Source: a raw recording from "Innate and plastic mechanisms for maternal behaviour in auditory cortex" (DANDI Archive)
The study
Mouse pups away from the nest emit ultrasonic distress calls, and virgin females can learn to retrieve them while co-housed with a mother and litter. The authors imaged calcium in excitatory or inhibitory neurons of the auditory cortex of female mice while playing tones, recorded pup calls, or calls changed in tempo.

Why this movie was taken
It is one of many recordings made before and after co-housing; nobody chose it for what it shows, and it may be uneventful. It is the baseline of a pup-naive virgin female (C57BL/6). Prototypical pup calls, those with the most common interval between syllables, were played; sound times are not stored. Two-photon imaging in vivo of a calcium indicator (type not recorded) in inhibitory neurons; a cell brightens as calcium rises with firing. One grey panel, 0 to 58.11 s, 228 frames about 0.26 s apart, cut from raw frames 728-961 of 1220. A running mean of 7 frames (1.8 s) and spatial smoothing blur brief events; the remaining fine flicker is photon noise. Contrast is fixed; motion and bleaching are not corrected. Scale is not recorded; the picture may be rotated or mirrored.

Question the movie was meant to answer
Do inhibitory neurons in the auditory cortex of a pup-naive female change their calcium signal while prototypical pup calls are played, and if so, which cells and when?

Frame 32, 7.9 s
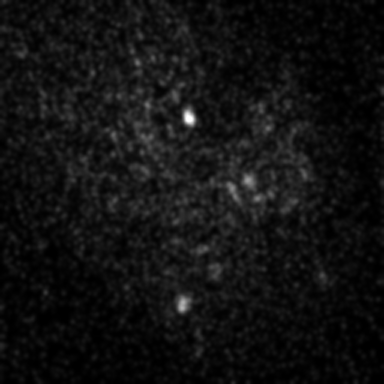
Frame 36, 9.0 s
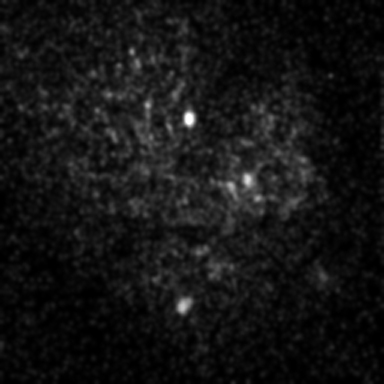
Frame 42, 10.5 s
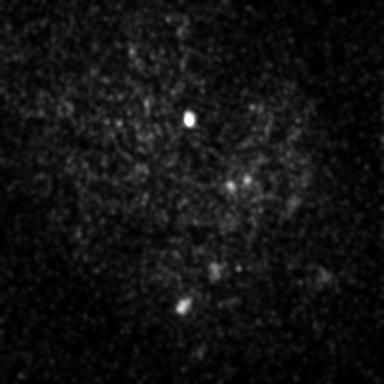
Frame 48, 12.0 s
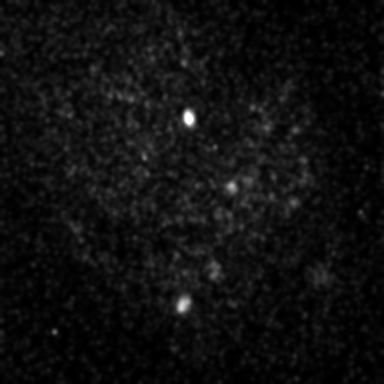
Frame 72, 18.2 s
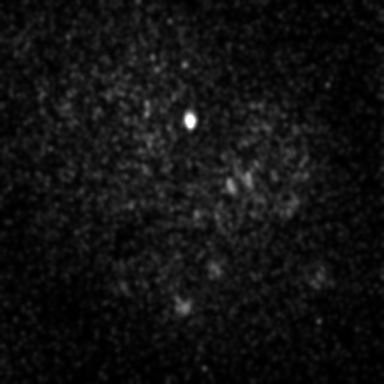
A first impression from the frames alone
Five shared calcium rises at nearly constant spacing, without decrement, in a pup-naive female. Seen and measured in the notes: the neuropil peaks near 9.2, 19.7, 29.7, 39.7 and 50.4 s, 31-41% above rest, and the farther pair member brightens each time. Onsets (7.4, 17.7, 27.9, 38.1, 48.4 s) are spaced 10.2-10.3 s apart, more evenly than the peaks. The gaps are mostly flat, and the dark margins do not follow. Inference: an external clock, most simply the calls, drives a coordinated inhibitory response before maternal experience, with little adaptation over a minute. Vasomotion near 0.1 Hz or a periodic movement remains possible, but brief pulses with flat gaps fit vasomotion poorly.

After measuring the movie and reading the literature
Inhibitory neurites brighten together every ten seconds
In one recording from a mouse that had never met pups, the fine processes of inhibitory neurons in hearing cortex and one nearby cell brightened together five times about 10.24 seconds apart, probably because of each played pup call, although no sound log was available to prove it.

The cause cannot be tested here: there is no sound log, silent recording, blank trial or calcium-independent channel. What can be checked is the pattern, and it is real in this one recording. The mesh of inhibitory processes brightens in 5 of 5 trials, in 59 of 81 neuropil tiles every time. Peak change is 35-47% above the display floor, and the dark corners change by at most 0.3 raw units on average, against 5-10 in neuropil. The farther cell of the close pair rises 5 of 5 times after its surround is subtracted. Few others do: 7 of 24 bright structures, and the bright oval is not reliable.

Half-rise times fit a line with a slope of 40.05 frames and a residual of 0.11 s. Modelled onsets fall about 3-4 frames after multiples of 40 counted from recording start, although the fit is loosely constrained. Earlier landmarks are looser (10% rise: residual 1.8 frames), and a free scan slightly prefers 39.75 frames. The file length, 30 x 40 + 20, and three prototype names suggest three calls, ten times each; this is arithmetic after the fact, and the tone file does not fit it. A trial clock is therefore likely, and the played call its simplest content.

The processing could not have made the rhythm: a 7-frame mean cannot produce a 40-frame period. It does blur each rise, and only one excerpt was seen. Motion terms explain 19% of the variance; every rise survives their removal, but four become smaller. A sixth rise, off the grid, begins near frame 950 with a shift of 1-1.6 pixels, so movement can matter.

The main evidence against a general claim comes from the other movies. None of five shows this rhythm in neuropil. In two mice that heard prototypical calls, a planted signal of the same size was recovered at 40 of 40 phases, so a response that large is absent there; in the three other files the test is weaker, worst in the same mouse's other call movie (18 of 40). Averaged bright structures do lean to the same grid (pooled p 0.001-0.006), while pooled neuropil does not (0.12-0.30). The finding belongs to one mouse and one field.

'Without decrement' means only that five late trials resolve no trend; the last two are the smallest. Adaptation over the session is untested, as is any link to maternal learning.

Inhibitory call responses in naive females are expected from the source abstract; the paper could not be opened. The nearest paper opened reports bulk call-evoked calcium in virgin auditory cortex before retrieval. What remains new is a trial-by-trial example in inhibitory neuropil, plus a possible trial interval for aligning these files.

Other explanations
1. Sound-triggered arousal or movement rather than direct auditory drive: about 10%. For: motion terms explain 19% of variance; x shift is positive in 4 of 5 events (0.38, -0.31, 0.33, 0.36, 0.40 px); the off-grid rise comes with a y shift. Against: all 5 rises survive regression (5.4-10.1 units), although four shrink (9.1 to 5.4, 10.2 to 6.4, 8.2 to 5.4, 7.9 to 6.7).
2. A click, light or other non-call event on the trial clock: about 7%. Not testable without blank trials.
3. Spontaneous, movement-related or vascular rhythm near 0.1 Hz unrelated to the trials: about 6%. For: the off-grid rise and 0 of 5 repeats. Against: 0.11 s residual, flat gaps.
4. Laser, detector or focus change: about 2%. Against: unequal fractional changes, small margin changes.
As a separate question, the far cell being only neuropil spill: about 15%; against, 5 of 5 after ring subtraction.

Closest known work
- Nearest opened: PMC8387235, passages. Same: call-evoked bulk calcium in virgin auditory cortex before retrieval begins. Different: fibre photometry, GCaMP6s in wild-type mice, not inhibitory-specific, and followed through co-housing. What is left as new: the rises are seen here in inhibitory neuropil, trial by trial, in one naive mouse.
- PMC7677212, source: not opened; abstract only. Same: inhibitory call responses in naive females. Different: about tuning to syllable interval.
- PMC4649022, passages opened: commentary on Marlin 2015; excitation and inhibition to calls not balanced in naive virgins. Different: whole-cell recordings.
- PMC9946766, passages opened: reports stronger call-evoked inhibition in mothers than virgins, citing others.
- PMC13321355, passages opened: call-evoked cFos, naive and experienced.
- PMC5253927, passages opened: maternal plasticity of inhibitory markers.
- PMC6795264: not in the open collection.

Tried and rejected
- Repeated frames: none.
- Processing as the source: the 7-frame mean spans 1.8 s and cannot make a 40-frame period; fixed contrast and smoothing do not vary in time. It does blur onsets and duration. One excerpt of 234 of 1220 raw frames may have been a favourable stretch, and this cannot be checked.
- Motion as sole cause: rejected by regression, although it lowers four amplitudes.
- Main-sized neuropil rhythm in other movies: absent in other2 and other3 with a working positive control; less sensitive in other4, other5 and other6.
- Pooled neuropil alignment in all five movies: not found, p 0.12-0.30. The morph movie's neuropil ranks 36 of 40 at phase 0.
- 20-frame rhythm in tones (rank 2 of 20): suggestive only, file has motion.
- 20-frame rhythm in other3 (rank 1 of 20): not relied on, autocorrelation near 0.04.
- Decrement: not resolvable from five trials.
- Fitted rise constants: at bounds in 3 of 5, not used.

